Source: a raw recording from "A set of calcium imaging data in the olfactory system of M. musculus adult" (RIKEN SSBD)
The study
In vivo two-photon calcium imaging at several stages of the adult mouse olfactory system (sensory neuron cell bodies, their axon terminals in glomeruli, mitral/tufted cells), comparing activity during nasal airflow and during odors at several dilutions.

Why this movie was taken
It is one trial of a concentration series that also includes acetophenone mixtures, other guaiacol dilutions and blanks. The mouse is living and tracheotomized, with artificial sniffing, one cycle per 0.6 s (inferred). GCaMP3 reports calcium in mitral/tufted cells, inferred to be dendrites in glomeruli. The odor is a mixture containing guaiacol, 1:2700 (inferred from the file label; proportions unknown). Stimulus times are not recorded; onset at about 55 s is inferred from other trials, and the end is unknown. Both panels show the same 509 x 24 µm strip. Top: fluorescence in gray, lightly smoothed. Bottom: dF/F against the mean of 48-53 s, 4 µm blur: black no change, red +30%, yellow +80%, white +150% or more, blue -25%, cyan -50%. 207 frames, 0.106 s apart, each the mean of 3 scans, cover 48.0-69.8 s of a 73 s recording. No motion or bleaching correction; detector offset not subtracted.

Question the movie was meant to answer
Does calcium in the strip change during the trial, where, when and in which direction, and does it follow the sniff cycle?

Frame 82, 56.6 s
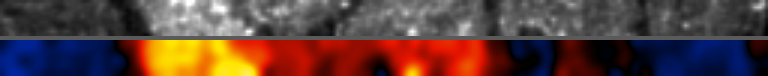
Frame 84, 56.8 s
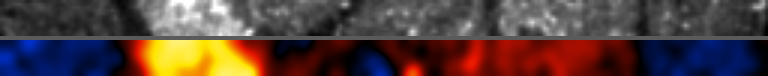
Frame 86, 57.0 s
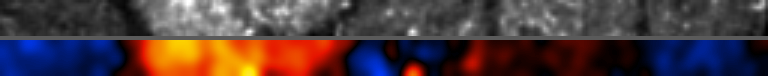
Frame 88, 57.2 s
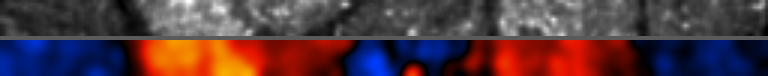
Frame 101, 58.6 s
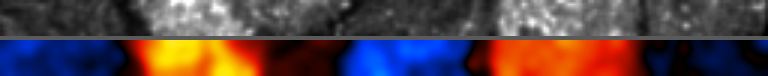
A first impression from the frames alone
Odor retimes one glomerulus within the sniff, and the delay relaxes over seconds. Seen: the second and third pulse almost together before odor. During odor the third peaks about 0.2 s later while the second nearly keeps its timing, so they alternate (59.1 s versus 59.4 s). The lag persists well after probable offset and is still about 0.1 s at the end. Established: sniff phase can carry odor information in mitral/tufted cells. Inference: slow relaxation after odor suggests a lasting change of state, such as plastic inhibition, adapted early airflow drive that unmasks a later component, or lingering odor, rather than moment-to-moment odor input alone. The notes say the shift recurs at 1:8100 and is absent in the blank.

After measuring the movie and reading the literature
Odor delays one glomerulus; delay can outlast odor
In one mouse, each of four odor trials made one smell-processing unit of the brain fire about a fifth of a second later in every sniff; in three of the four the delay faded only over seconds after the odor probably ended, and after the strongest odor it was almost gone within two seconds.

What cannot be tested comes first. There is no odor or airflow trace, no repeat of any condition, one mouse, and no recording of the sensory input. The cause of what follows is therefore open.

Before odor, every glomerulus in this strip of mouse olfactory bulb pulses with the artificial sniff, each at its own moment. The rhythm is machine-steady (1.665-1.670 Hz in five of five movies), so each can be timed against a fixed clock.

The observation holds. In the main trial the third glomerulus leads the second by 0.04 s before odor, lags by 0.22 s during odor, and still lags by 0.11 s at the end. Mostly the third moves. Its trough, onset and peak all shift and the rise is no slower, although the pulse triples, which answers the reader's refutation test. The shift is uniform within the glomerulus.

The delay, 0.20-0.23 s, appears in four of four odor trials and not in the one blank. The second glomerulus is a poor reference, because its own pre-odor phase differs between trials.

Persistence is narrower: three of four. The delay is incomplete at the end after both guaiacol dilutions, gone after acetophenone 1:2700 by about 69 s, and already down to 0.03 s at 63-65 s after acetophenone 1:100. In that trial the pulse is still about twice its baseline size, so size does not set the delay. A stronger odor leaving a shorter delay speaks against simple lingering odor here, but rests on one pair of trials. The fifth glomerulus speaks the other way: its delay stays at 0.12 s after the strongest odor and fades after weaker ones.

The idea that recovering airflow drive adds to a fixed late component was tested. One sliding pulse fits better than a sum of the recorded pulses in three of three slow trials from 64 s on. Just after offset the guaiacol fits are close, and acetophenone 1:100 does not discriminate. Simulating fixed pulses with indicator decay, nonlinearity and the movie's averaging never reproduced the failure of the sum (18 settings). Averaging could still hide narrow sub-pulses.

I favor a real odor-evoked retiming plus an after-effect (about 50%), with residual odor close behind (about 40%). Plasticity in the bulb and adaptation in the nose cannot be separated. The probable source, Iwata and colleagues 2017, was not open and was not read; odor-dependent phase is in its title. The nearest paper opened describes odor-evoked phase shifts in mitral cells. What may be new is only the slow, size-independent return, in one glomerulus of one mouse.

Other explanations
Residual odor in nose or tubing: about 40%; untestable here. For: G5 above, raised G3 amplitude. Against: G3 returns fastest after the strongest odor.
Reweighting of two fixed pulses (recovering airflow drive plus persistent late drive): under 10% in the simple form. Against: unexplained variance at 65.4-67.6 s is 0.03-0.09 for one shifted odor pulse and 0.09-0.25 for the mix in 3 of 3 slow trials; 0 of 400 noise simulations per trial matched. New test: with fixed pulses, indicator decay, nonlinearity and 3-scan averaging simulated in 18 settings, the mix left at most 0.019 and beat or tied the shift in all 18. For: at 63 s in the two guaiacol trials the two are close (0.033 v 0.043; 0.025 v 0.027), and in Acp 1:100 the mix equals or beats the shifted odor pulse in 4 of 5 windows, where there is almost no shift left to explain; broad pulses with strong nonlinearity nearly tie. Pulses that change width are not excluded.
Slower rise at larger amplitude: under 3%.
Clock jump or common delay: under 3% for 0.2 s. A small common lag is not excluded: the first glomerulus lags 0.02-0.05 s after odor in the main movie and 0.02-0.04 s in the blank.
Bleed or movement: under 3%.
Processing: the 3-scan mean and excerpting are the same in the blank, and simulated averaging does not create a sliding pulse. Averaging limits timing and could hide two narrow sub-pulses; trial excerpts stop at 69.8 s, so full recovery after guaiacol is unseen.

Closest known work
Nearest opened: PMC7378796 (passages), respiration-locking in mouse bulb, with a section on odor-evoked phase shift in putative mitral cells and citing phase advance under odor. Same: odor moves sniff phase. Differs: here a delay of a whole glomerulus at fixed sniff rate. Left as new, if the source does not have it: the gradual return of that delay in 3 of 4 trials, independent of pulse amplitude.
Iwata et al. 2017 (not open, not read): probable source; probably reports the odor-dependent phase.
PMC4672005 (opened, passages): mitral/tufted temporal profiles change with concentration and adaptation. Same: timing changes over sniffs. Differs: within odor, not a post-odor return.
PMC8059884 (opened, passages): some glutamate responses return slowly after odor. Differs: amplitude, not phase.
PMC3761593, persisting odor 'afterimage' (title; unavailable): not checked.
PMC6597857 (opened), PMC3610170 (opened), PMC8474650 (opened), PMC3027679 (opened), PMC13116878 (opened): related; the passages read do not show this.

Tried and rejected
Tested and disfavored: amplitude-dependent calcium rise; drifting clock; bleed and heterogeneity; linear reweighting of two fixed pulses and the same with indicator nonlinearity and averaging. G2 as universal reference was rejected; a fixed clock was used. A link between G3's relaxation and recovery of the suppressed fourth glomerulus was judged by eye only: after Acp 1:100 G3 is back by about 64 s, the fourth near 67 s. Not possible: sniff-rate change, single scans, airflow trace, sensory terminals, repeats. Ten searches found no report of the post-odor phase relaxation, weak evidence since the probable source is unread.

